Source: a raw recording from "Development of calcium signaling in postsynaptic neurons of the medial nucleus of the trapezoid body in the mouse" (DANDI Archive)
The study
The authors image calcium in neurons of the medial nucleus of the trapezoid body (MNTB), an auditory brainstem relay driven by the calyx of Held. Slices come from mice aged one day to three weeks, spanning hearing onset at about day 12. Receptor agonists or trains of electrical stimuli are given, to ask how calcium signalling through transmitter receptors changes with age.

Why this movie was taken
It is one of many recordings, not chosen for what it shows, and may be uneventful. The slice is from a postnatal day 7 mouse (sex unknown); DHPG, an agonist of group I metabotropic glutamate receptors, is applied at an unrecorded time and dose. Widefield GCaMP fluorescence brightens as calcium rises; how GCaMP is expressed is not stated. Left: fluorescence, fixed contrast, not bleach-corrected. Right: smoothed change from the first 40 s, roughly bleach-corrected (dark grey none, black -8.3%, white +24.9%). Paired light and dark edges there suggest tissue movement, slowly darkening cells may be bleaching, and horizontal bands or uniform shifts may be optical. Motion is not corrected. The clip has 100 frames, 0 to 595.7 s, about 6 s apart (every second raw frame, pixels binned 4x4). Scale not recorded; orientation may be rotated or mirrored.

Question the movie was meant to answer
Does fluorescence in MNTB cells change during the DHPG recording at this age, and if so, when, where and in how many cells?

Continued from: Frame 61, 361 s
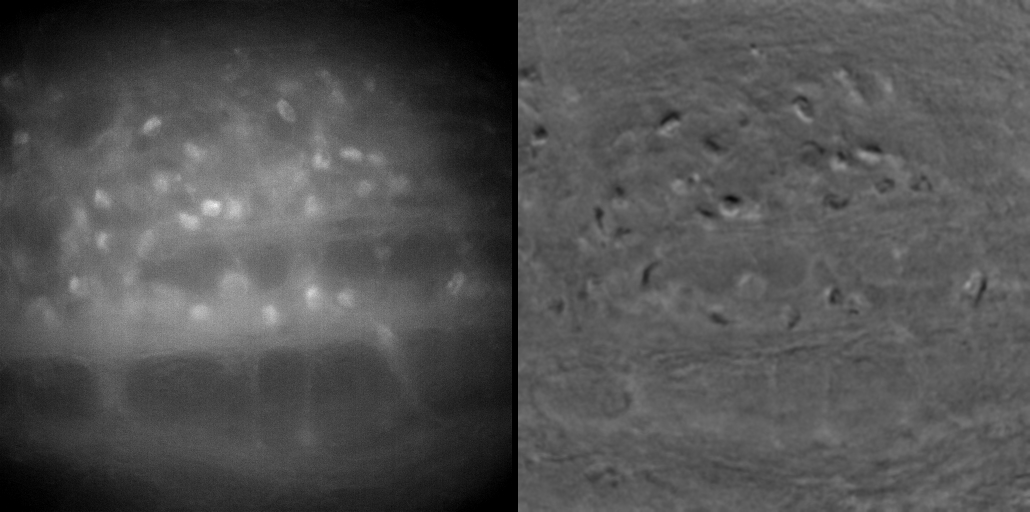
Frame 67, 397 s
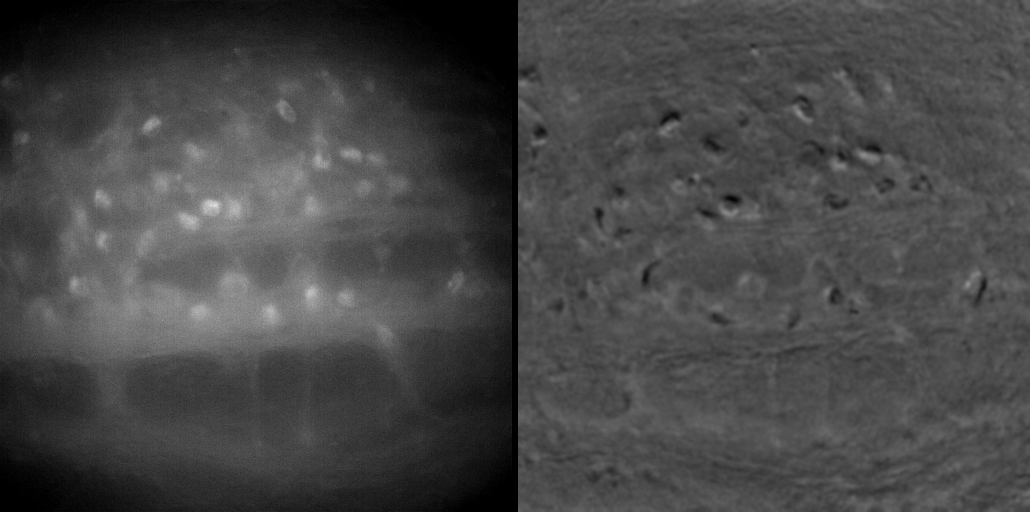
Most MNTB neurons still show no calcium response through 397 s. No soma newly brightens as a whole, and the paired edges around individual cells stay almost fixed. The dim soma beside the brightest cell still stands out more than it did before 150 s but continues to lose its excess gradually, as a slow calcium decay or a returning focus would.

The shared brightness finishes most of its slow decline, the nucleus reaching about 2% above baseline by 397 s. Over this, margins brighten at 367 to 373 s and again at 385 s, in straight bands that leave the central field little changed. Such one- or two-sample bands across axons and cell-poor tissue are brief illumination or camera effects, not repeated store release. The return toward no-change further weakens the case for a sustained tissue-wide rise.

A small branched body in the fibre-crossed zone and a thin strand below the fibre border show up more easily now that the map is dark, but neither gains brightness over its own surroundings. They could be glia or vessel-associated processes, and nothing here indicates calcium in them.

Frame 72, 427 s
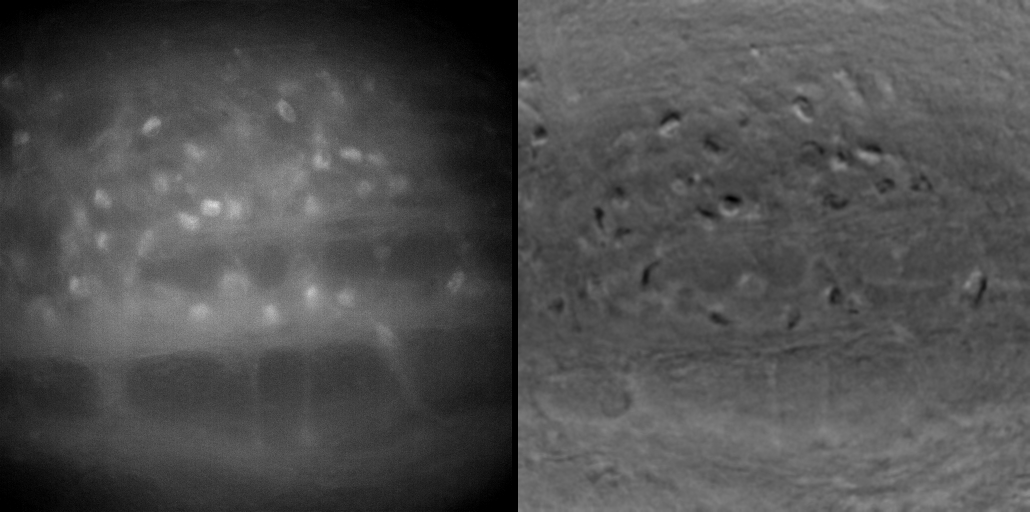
The MNTB neurons show no new calcium response through 427 s. From 397 to 415 s, with the background even and close to no-change, the labelled somata keep their places and paired edges and none brightens as a whole. A strong, lasting mGluR1/5-driven store release in this stretch should have been visible, although if the earlier bright plateau marked the drug, most of it has probably left by now. The dim soma beside the brightest cell is fading slowly.

Extra brightness then returns at the outer margins, sharply by 427 s, while the cell-rich nucleus changes little. It lies in straight bands that cross cell-poor tissue and fibres and follow no somata or processes, so it is a brief illumination or camera effect and not glial or neuronal calcium.

The small branched body, the strand below the fibre border and the rim of the large pale body stay steady rather than rising and decaying. A lasting small focus offset explains them more simply than calcium, although a weak sustained signal cannot be excluded.

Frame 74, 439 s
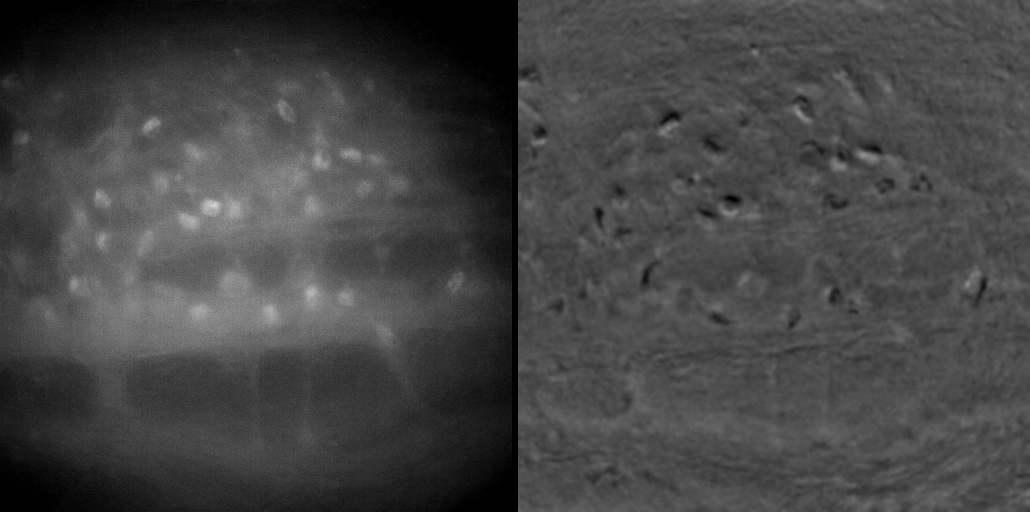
The MNTB neurons still show no new calcium response at 439 s; the extra brightness at the margins ended instead. It holds at 433 s, then disappears by 439 s from the same straight bands across the outer margins and the cell-poor tissue beyond the fibre border, while the cell-rich nucleus hardly changes. Pumps clearing calcium after mGluR1/5-driven release would dim responding somata or processes, whereas this loss crosses axon bundles and cell-poor tissue without regard to either, so a brief illumination or camera effect is likelier.

The labelled somata keep their places and paired edges, so the slice hardly moved. With the map again fairly even and near no-change, no strong somatic rise emerges. The large pale body keeps its faint light rim, and the thin strand below the fibre border also persists as the bands go. Both therefore belong to the tissue rather than the added light, but their steadiness still fits a small focus offset better than a calcium transient.

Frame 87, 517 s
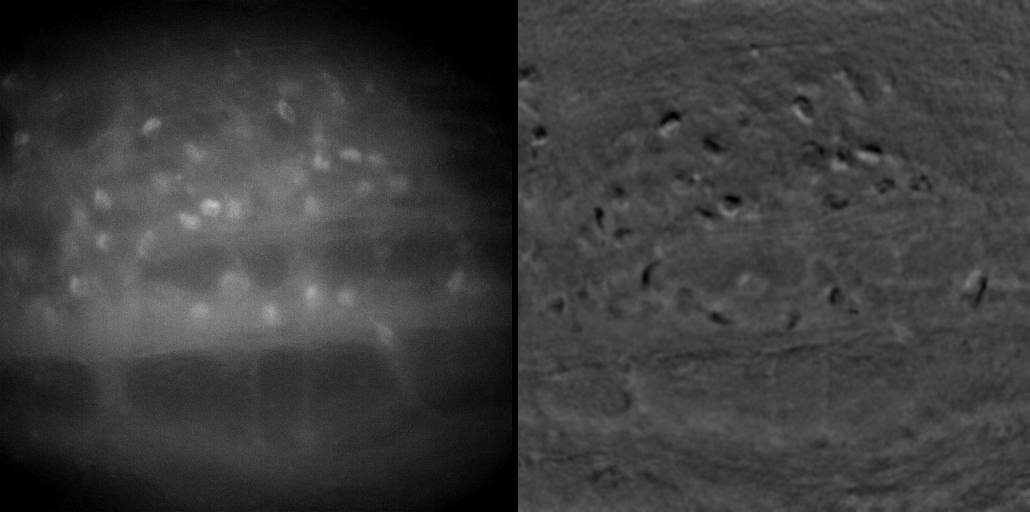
The MNTB neurons show no new calcium response through 517 s. The background stays close to no-change, settling slightly darker, apart from one brief pair of straight bands at the margins at 475 s, which leaves the nucleus unchanged and is an illumination or camera effect. The labelled somata keep their places and paired edges, and none brightens as a whole, so a strong, lasting store release through mGluR1/5 should have stood out here.

The clearer trend runs the other way. Labelled somata gradually lose contrast with the tissue around them, by roughly a tenth over this stretch, as expected from bleaching together with slow defocus. The dim soma beside the brightest cell fades too and is now approaching its early level. In the fibre-bordered cell band, two or so faint rounded patches are slightly darker than their surroundings throughout. They may be out-of-focus cell bodies bleaching faster than the tissue average or drifting further from focus; a real fall in resting calcium is possible but cannot be told apart here. The large pale body's light rim looks like a one-sided crescent, which favours a small shift or focus change over a calcium rise throughout its cytoplasm.

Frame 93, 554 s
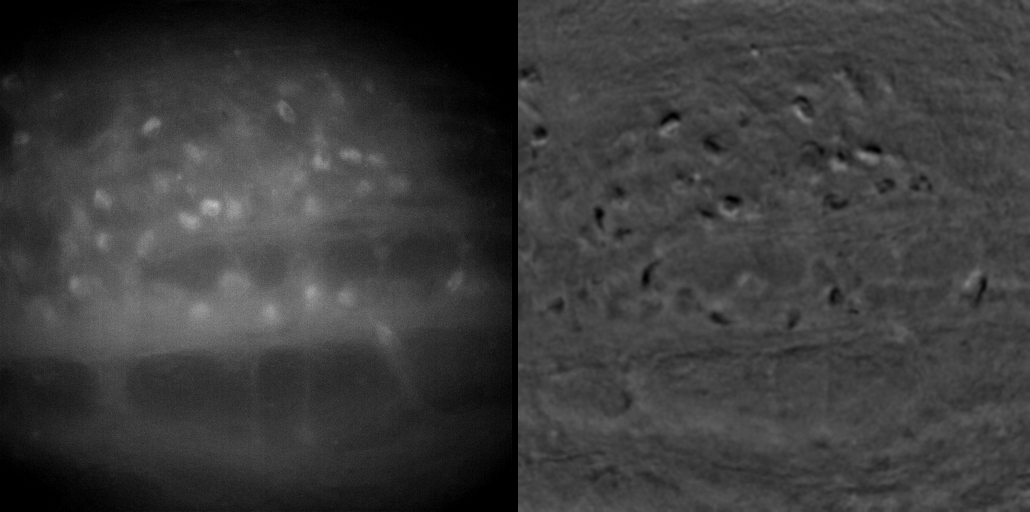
The MNTB neurons show no new calcium response through 554 s. The labelled somata keep their places and paired edges, none brightens as a whole, and the slice is nearly still. The faint overall lightening near 536 s is only a fraction of a percent and fades within a sample or two across cells and fibres alike, so it is not a cellular event. The darker rounded patches in the fibre-bordered band and the large pale body's crescent simply persist, which suits a stable focus offset or bleaching better than calcium being released and cleared.

A response at this age was plausible. In another recording of this dataset from a postnatal day 7 slice during a DHPG application, many whole somata brighten one after another from about 105 s and fade over minutes. A near-absence here could mean weak receptor coupling, poorly filled stores in quiet cells, slice health, or DHPG that never arrived in effective amounts. Without a known application time or a positive control within this clip, these cannot be separated.

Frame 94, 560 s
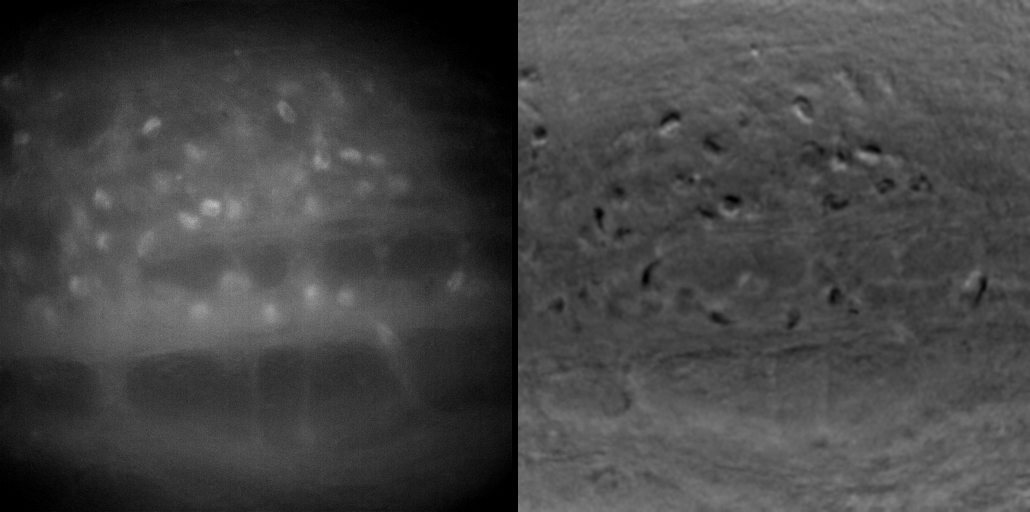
The MNTB neurons still show no new calcium response at 560 s; brightness at the margins has returned in one 6 s step. It lies at two opposite outer margins and in the cell-poor tissue beyond the fibre border, while the cell-rich nucleus and its fibre-bordered cell band do not follow. Store release through mGluR1/5 should raise calcium in responsive somata or processes, but this gain forms straight bands across axon bundles and cell-poor tissue. It repeats the earlier brief episodes, so an illumination or camera effect is likelier than a late DHPG effect on neurons or glia.

The labelled somata keep their places and paired edges, and the large pale body's crescent and the darker rounded patches persist unchanged, so the slice hardly moved. The thin strands crossing the fibre zone show at most a slight gain in contrast, too small to read as calcium.

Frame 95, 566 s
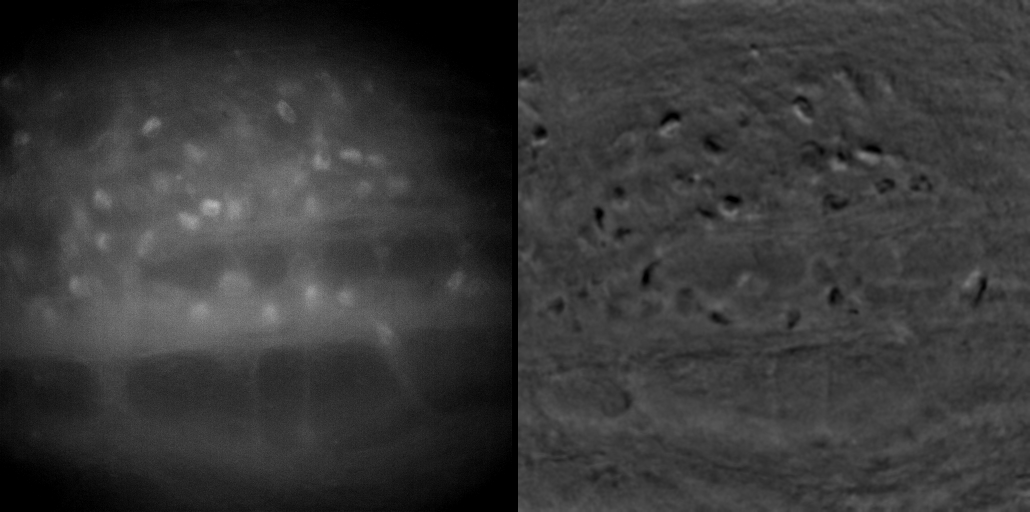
The MNTB neurons still show no calcium response at 566 s; the extra brightness at the margins has gone within one 6 s step. The loss is greatest at the outer margins and in the cell-poor tissue beyond the fibre border, in the same straight bands that appeared at 560 s. The nucleus and its fibre-bordered cell band also dim by about 1%, although they had not brightened, so this is a second, small change in overall light rather than the same bands reaching over the cells. Pumps clearing calcium released through mGluR1/5 would dim responding somata or glial processes, whereas both changes run across axon bundles and tissue with few cells.

The labelled somata, including the ring-like cell at the far flank, keep their places and paired edges, so the slice hardly moved. With the map nearly even and close to no-change, no whole-soma rise was left behind. A strong, lasting late DHPG response is therefore unlikely, though a weak one in fine processes could be missed.

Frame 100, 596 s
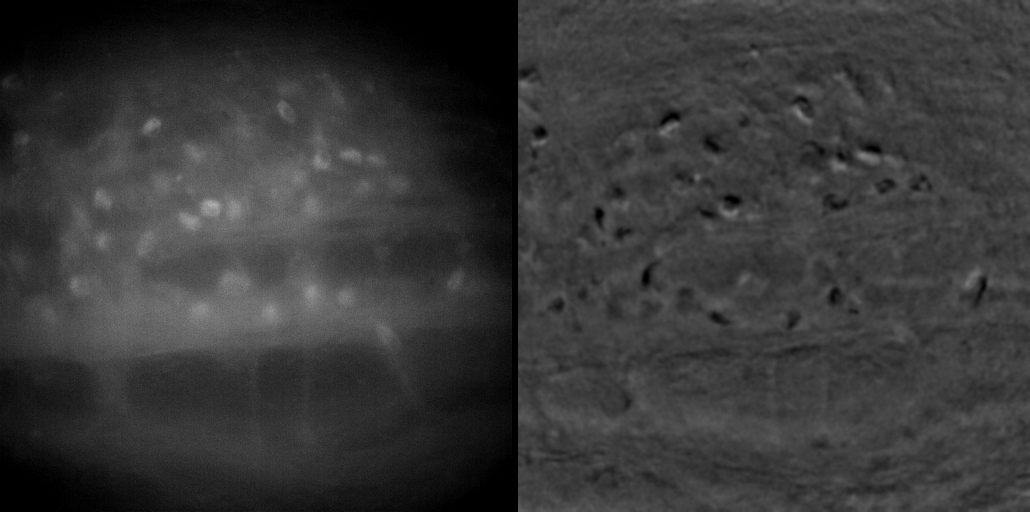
The MNTB neurons end the recording without a clear population calcium response. From 566 to 596 s no soma brightens as a whole, and the paired edges, the large pale body's crescent and the darker rounded patches all hold steady. The slight lightening around 578 to 590 s is below 1% and not cell-shaped.

Over the full 596 s, I count no unambiguous responder and two tentative ones: the dim soma beside the brightest cell, which gained slowly from about 162 s to 340 s and then faded, and a second soma deeper in the nucleus. Both overlap the bright plateau of about 144 to 340 s, which raised cells and fibres alike and was probably light added by a solution, perhaps the one carrying DHPG. Elsewhere the somata mainly drifted and faded. Displacement developed unevenly for minutes, not just in the first 100 s, and labelled bodies lost about a third of their contrast, probably through bleaching and focus loss, which could cancel a small rise. No strong, widespread mGluR1/5-driven release is visible, but this cannot show that the pathway is absent at postnatal day 7.

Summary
In the MNTB, each principal neuron normally receives one calyx of Held and turns its spikes into glycinergic inhibition. DHPG bypasses that synapse: mGluR1/5, through Gq and IP3, can release calcium from the endoplasmic reticulum, and GCaMP should then brighten whole somata or processes. At 0 s, roughly 25 to 30 labelled bodies sit among probable trapezoid axon bundles. From about 24 to 36 s, paired edges develop on one flank as the slice shifts; that flank later returns while deeper nucleus keeps drifting for minutes. The largest change is a field-wide brightening that starts at 138 to 144 s, holds at about 12 to 13% in the nucleus until 319 s and is nearly gone by 397 s. Somata and adjacent tissue gain the same light, so it is probably added light, such as fluorescence of an incoming solution, and may mark the drug, though this is unproven. Separate one- or two-sample brightenings at the margins (for example 66, 247, 331, 475 and 560 s) form straight bands and are illumination or camera effects. Labelled bodies lose about a third of their contrast by 596 s, probably through bleaching and focus loss.

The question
The movie answers partly. Fluorescence changes strongly from about 144 to 390 s, but nearly everywhere and not cell by cell. I count no unambiguous responding cell and two tentative ones. A dim soma beside the brightest cell, at the fibre-bordered edge of the nucleus, gains about 60 to 70% over its surroundings between 162 and 340 s, then fades; a second soma deeper in the nucleus gains about 40%. On average the other somata stand out no more during the plateau than before, so a strong, widespread response is unlikely. In other postnatal day 7 DHPG recordings of this dataset, one shows many whole somata brightening over minutes, and two show a similar field-wide plateau, one of them rising by a similar amount of light although its GCaMP is much brighter, which supports added light. Brief, weak or fine-process signals could be missed, and bleaching or focus loss could cancel a small rise. With timing and dose unknown, absence of the pathway is not shown.

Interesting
1. The dim soma beside the brightest cell rises with the plateau, keeps its width, stays raised as the shared light leaves, and then fades. It could be a slow mGluR1/5 calcium response or a neuron drifting through focus. Confidence in the change is high, in calcium low to moderate. Repeating with Z-stacks, a calcium-insensitive marker and mGluR1/5 blockers would separate these.

2. The plateau has a ramp, a level of about three minutes and a slower fall, like a drug entering and leaving the bath. It could be solution fluorescence, a bath-level change or, less likely, diffuse neuropil calcium. Confidence that it is mostly not cell-selective is high, in its source moderate. Applying the same solution to tissue without GCaMP, and vehicle alone, would test this.

3. A large pale body and thin strands in the fibre-crossed zones become clearer over the first five minutes; the strands began before the plateau and fade slightly afterwards. Slow focus drift is likeliest, with glial or vessel-associated processes possible for the strands and a swelling neuron less likely for the body. Confidence in the change is high, in its cause low. A viability dye and staining for GFAP, a vessel marker and MAP2 would help.

